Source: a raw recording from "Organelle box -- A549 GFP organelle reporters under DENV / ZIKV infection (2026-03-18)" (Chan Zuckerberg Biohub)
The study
Live A549 human lung adenocarcinoma cells, each well carrying one GFP-tagged organelle marker, were imaged in 3D every 6 h on a spinning-disk confocal under four conditions: two uninfected replicate wells, Dengue virus and Zika virus. The collection allows organelles and cell shape to be compared between infected and uninfected cells.

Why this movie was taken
It is one field of an uninfected control well (B5), one of 16 uninfected fields with this marker; nobody selected it for what it shows. Left panel: GFP-tagged ATP1B3, a marker for plasma membrane, as the archive's maximum projection, which may not span the whole cell depth; it is reduced in size and shown with gamma 0.7 and fixed contrast, and the brightest parts can saturate. Right panel: label-free phase of the same field, one plane, reconstructed from brightfield. Scale 0.353 µm per pixel. There are only 4 frames, at 0, 6, 12 and 18 h after the first, so cells can move, divide or detach unseen between them. Filming began a few hours after virus was added to the infected wells; no virus dose is given. No correction for bleaching, drift or focus was added.

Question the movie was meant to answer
Without virus, what do the ATP1B3 signal, cell shape and cell number do over 18 h, as a baseline for the infected wells?

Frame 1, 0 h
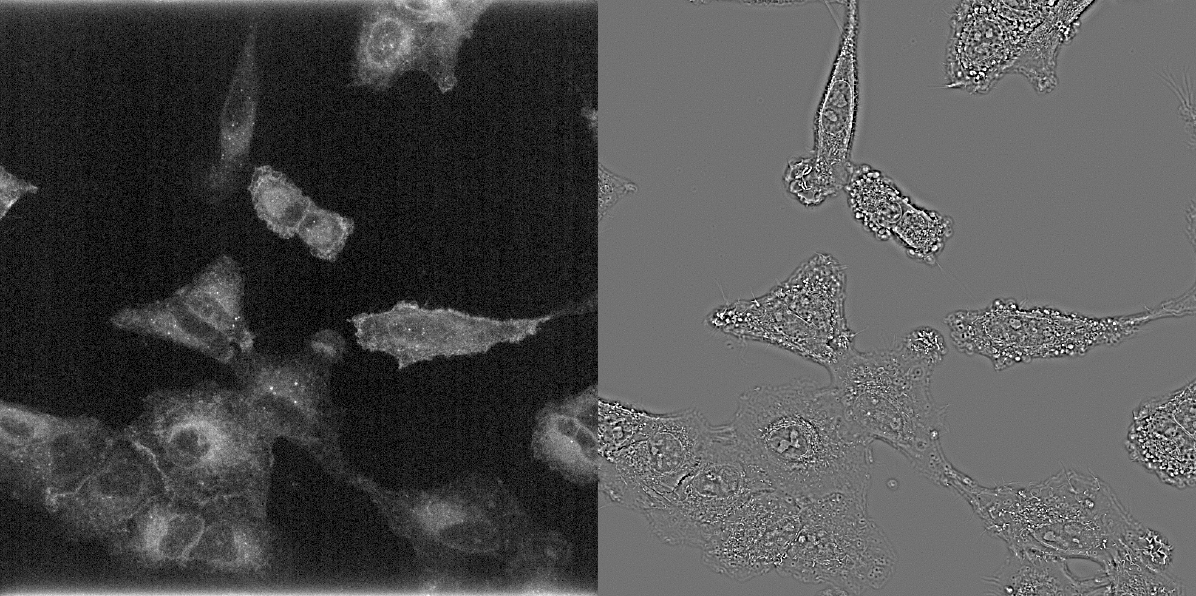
These A549 cells, a lung adenocarcinoma line of alveolar epithelial origin, report their surface through GFP-tagged ATP1B3, the β3 subunit of the Na,K-ATPase. From other work, β subunits pair with the catalytic α subunit in the ER, pass through the Golgi and help deliver the pump to the plasma membrane (PMC7073107), where it exports three Na⁺ for two K⁺ per ATP and so sustains membrane potential and cell volume. The membrane pool is set by delivery, endocytosis and degradation. This uninfected well asks how much that pool, cell shape and cell number drift without virus.

At the start the culture is sparse and healthy-looking. Some cells form a flat, spread island with ATP1B3 lining a few shared borders, while others are spindle-shaped with long tails, as in migrating cells. The compact touching pair carries ATP1B3 along its ruffled or blebbing rim and contact, and may be recent daughters. Signal also surrounds nuclei, probably pump in ER and Golgi, though projected upper membrane adds to it; scattered puncta are probably endosomes or lysosomes. Cells differ in brightness, which could reflect expression or height. The small rounded bodies, about 13–16 µm across, at the foot of one spindle, the corner of a flat cell and the end of another are continuous with those living cells, strongly folded and without a visible nucleus. They are most likely ruffling lobes of protruding membrane rather than separate dying cells.

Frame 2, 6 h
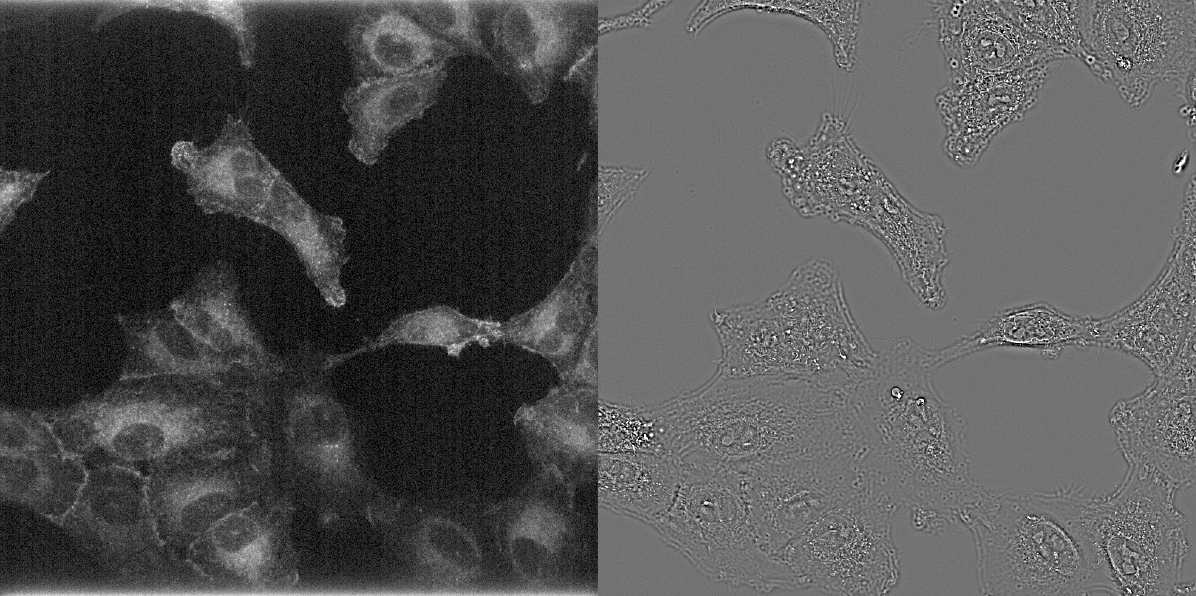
The culture is spreading and knitting together. The compact pair, if I have followed it correctly, has become a long, flat doublet that still shares an ATP1B3-lined contact, and its footprint has more than doubled, from about 700 to 1,600 µm². Its ruffled rim has given way to signal concentrated at rounded end lobes, which fits post-mitotic or post-plating spreading, probably driven by Rac-dependent actin protrusion and new adhesions. One end holds two adjacent nucleus-like dark areas, so it may be binucleate or include a third cell. The spindle that touched the pair has left its place: fine fibres now run from the doublet toward a tailed cell at the upper edge, so it either withdrew that way or joined the doublet.

The triangular group has also broadened by about half and flattened against the island, and ATP1B3 now lines more borders there, perhaps because cell contacts retain pumps, or simply because two membranes overlap. From other work, β1 and β2 subunits can themselves support adhesion (PMC6539428, PMC12040271); I know of no such evidence for β3. Perinuclear signal persists, suggesting continued biosynthetic or recycling pools.

Cells now bridge the island to the right-hand group, and more occupy the field; division and immigration cannot be separated across 6 h. The folded lobes at the cell ends have gone from their former places while new ones cap the doublet, as expected of short-lived ruffles. There is no sign of widespread death.

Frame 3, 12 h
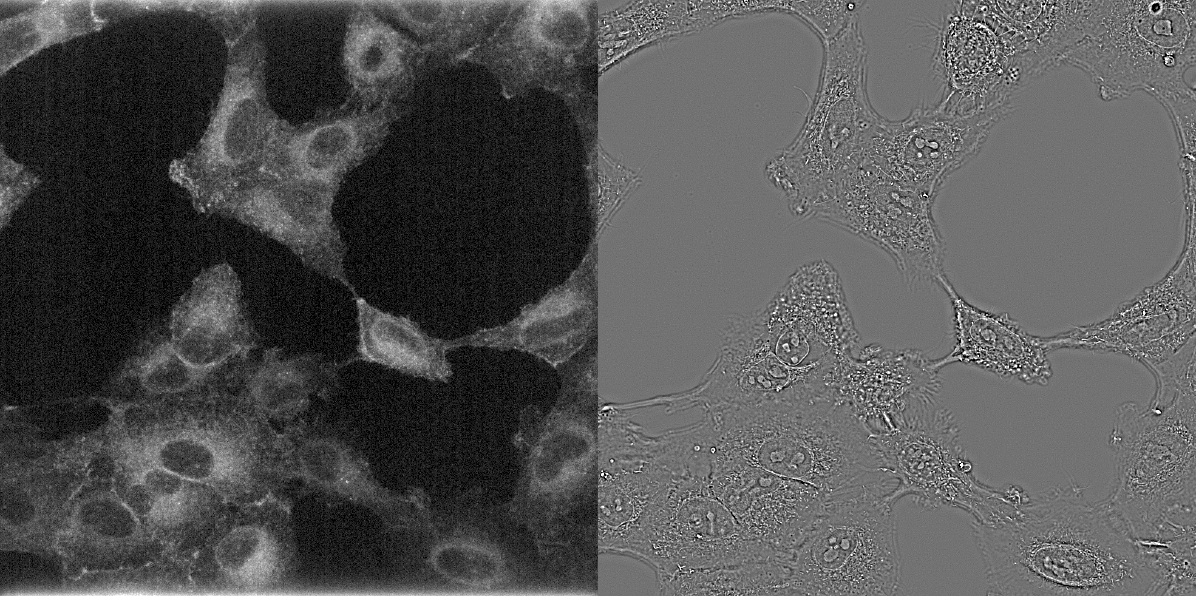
The culture is linking its islands into a loose network, with no clear mitosis or widespread death. The former doublet is now part of a flat cluster with three well-separated nuclei, touching neighbours above and to its upper right. One of the three most likely crawled in: the lower cell of the upper-right group has left its place, and a cell with a trailing sheet still reaching back there sits about 30 µm away, roughly 5 µm/h if it is the same one. That leaves two nuclei for the doublet, so the double nucleus at 6 h may have been one lobed nucleus, or a cell that has since left. The neighbour that stayed behind has drawn into a compact, rounded body with radial fibres; this could be retraction or an approach to division, but its chromosomes are not resolved.

If it is the same cell, the bridging spindle has drawn into a compact polygon held by thin tethers to the cluster, the right-hand group and the island. ATP1B3 marks its rim and brightens where it meets the cluster's tether. The concave free edges suggest actomyosin tension between adhesions.

Within the island, cells have shuffled and ATP1B3 outlines the left-hand borders less continuously, perhaps from contact remodelling. Signal around nuclei is sharper, consistent with ER and nuclear-envelope pools, but a different projected depth could cause both changes, so they do not show pump internalisation.

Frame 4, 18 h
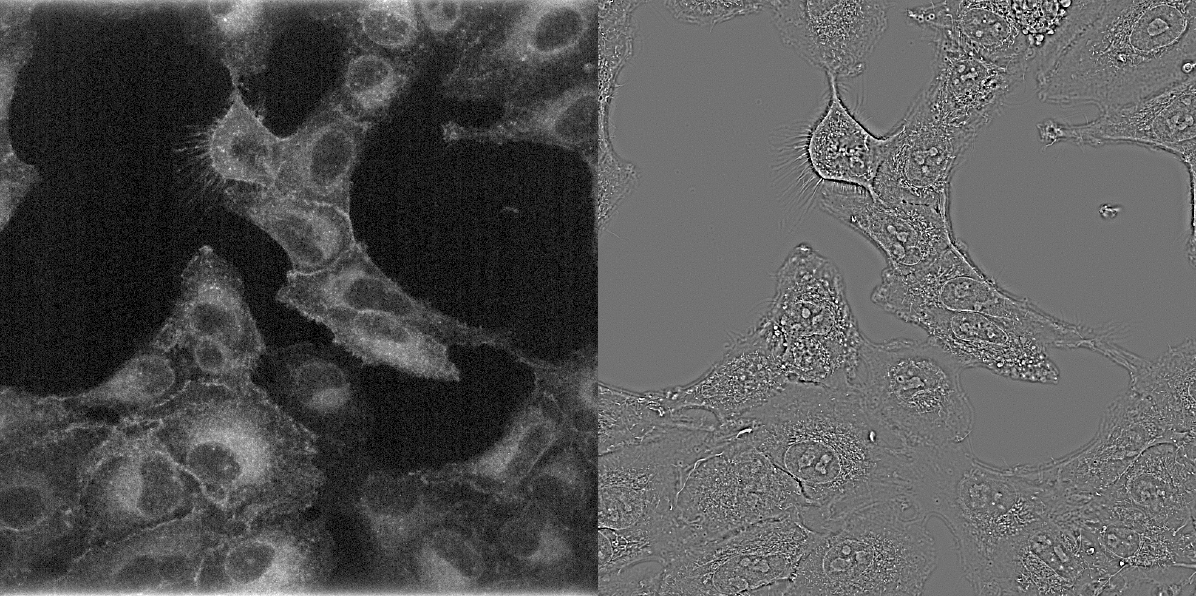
The network is thickening into continuous tissue-like strands, and one cell is very probably in mitosis. At the cluster's outer edge, a cell that lay spread 6 h earlier has pulled into a compact body with a string of thick, beaded bodies across its middle, as condensed chromosomes look, and no nuclear outline, while its neighbours keep smooth nuclei with round nucleoli. ATP1B3 is reduced in an irregular, fuzzy patch there instead of a sharp nuclear oval, as expected once the nuclear envelope has broken down. The cell leaves a fan of ATP1B3-bearing retraction fibres, roughly 10–15 µm long, over bare substrate. From other work, focal adhesions shrink at mitotic entry while small adhesions persist in such fibres, anchoring the rounding cell (PMC9106588). It has not yet become fully round.

Where one polygonal cell held the bridge, two elongated cells now lie side by side along an ATP1B3-lined border. The brighter one resembles the former polygon. The dimmer one, with a long process to the right-hand group, is probably the neighbour that sat at that group's edge, since that place is now empty, though daughters cannot be ruled out. ATP1B3 also lines their contact with the cluster.

The island's ATP1B3 borders are more continuous again, supporting contact remodelling or projection depth over lasting pump loss at 12 h. Crescents beside several nuclei fit a Golgi pool.

As a baseline, this field gains cells and contacts, by division or immigration, while surface and perinuclear ATP1B3 persist without widespread rounding or detachment.

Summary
ATP1B3 pairs with the Na,K-ATPase catalytic subunit and, from other work, helps carry the pump to the plasma membrane. Its signal here reports both the surface pool and probable ER, Golgi and endosomal pools. At 0 h, sparse A549 cells ranged from flat islands to spindles and a compact pair with a ruffled ATP1B3 rim. By 6 h, the pair's footprint had more than doubled and ATP1B3 lined more island borders, consistent with adhesion and pump retention at contacts, or simply two membranes overlapping. At 12 h, a cell had probably crawled into the pair's cluster, thin tethers joined the groups and a taut polygonal cell bridged them, probably under actomyosin tension. Nuclear outlines were sharper while some borders were less continuous. By 18 h, cells formed thicker strands, borders were again clearer, and one compact cell with condensed chromosome-like bodies, no nuclear outline and ATP1B3-bearing retraction fibres was very probably in mitosis. Division and immigration probably both filled the field; no division was followed to its end, and some identities across the gaps are guesses.

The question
The movie answers it partly. ATP1B3 persists at cell edges, contacts and around nuclei in all four frames, with no lasting loss of borders; 12 versus 18 h shows how much they fluctuate. Its mean brightness over the cell-covered area is almost the same at 0 and 18 h, varying by about 10% between; in three other control fields it ended unchanged to about 20% lower. Bleaching, projection depth and incomplete cell depth prevent a claim of constant protein amount. Cell cover rises from about half to 70% of the field. Cells become flatter and more connected from 0 to 6 h, then form strands at 12 and 18 h, though compact cells remain. Visible nuclei rise from roughly the high teens to the mid-twenties, but edge cells and immigration preclude a growth rate. Rounded cells with retraction fibres also occur in other control fields, some with separating or aligned chromosomes, so isolated rounding is part of the baseline and need not signal infection or death. Widespread death is absent, although isolated losses cannot be excluded. One field cannot define the control range.

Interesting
1. ATP1B3 marks the rim and retraction fibres of the probable mitotic cell at 18 h. Pump-bearing membrane may therefore stay at the surface through division, and the fibres could guide daughters as they respread; in other work they keep a memory of interphase shape (PMC7614879). I am confident of the fibres, fairly confident of mitosis, and unsure of their fate. Imaging every few minutes with a DNA dye, plus surface labelling of the pump, would test this.

2. Compact ATP1B3 puncta in cell interiors fall from about 41 to 17 per 10,000 µm² between 0 and 6 h and stay low at 12 and 18 h. Five other fields, infected ones included, also end lower than they began. Endocytic traffic may subside as cells settle after plating. Steady mean brightness makes bleaching a weak explanation here, but focus or projection depth could contribute. Confidence is low to moderate. Full-depth stacks with EEA1 and LAMP1, plus surface antibody uptake, would distinguish these.

3. Some island cells have small nucleus-like areas beside larger ones at 12 h, and nucleolus-like bodies there favour true nuclei, lobed or paired. A similar small ring in the triangular group at 18 h lies over granular cytoplasm without nucleoli, so it may be a vacuole or an overlapping cell. Abnormal nuclear division could explain the first. Confidence is low to moderate. DNA and lamin staining in 3D, with frequent imaging through mitosis, would tell.

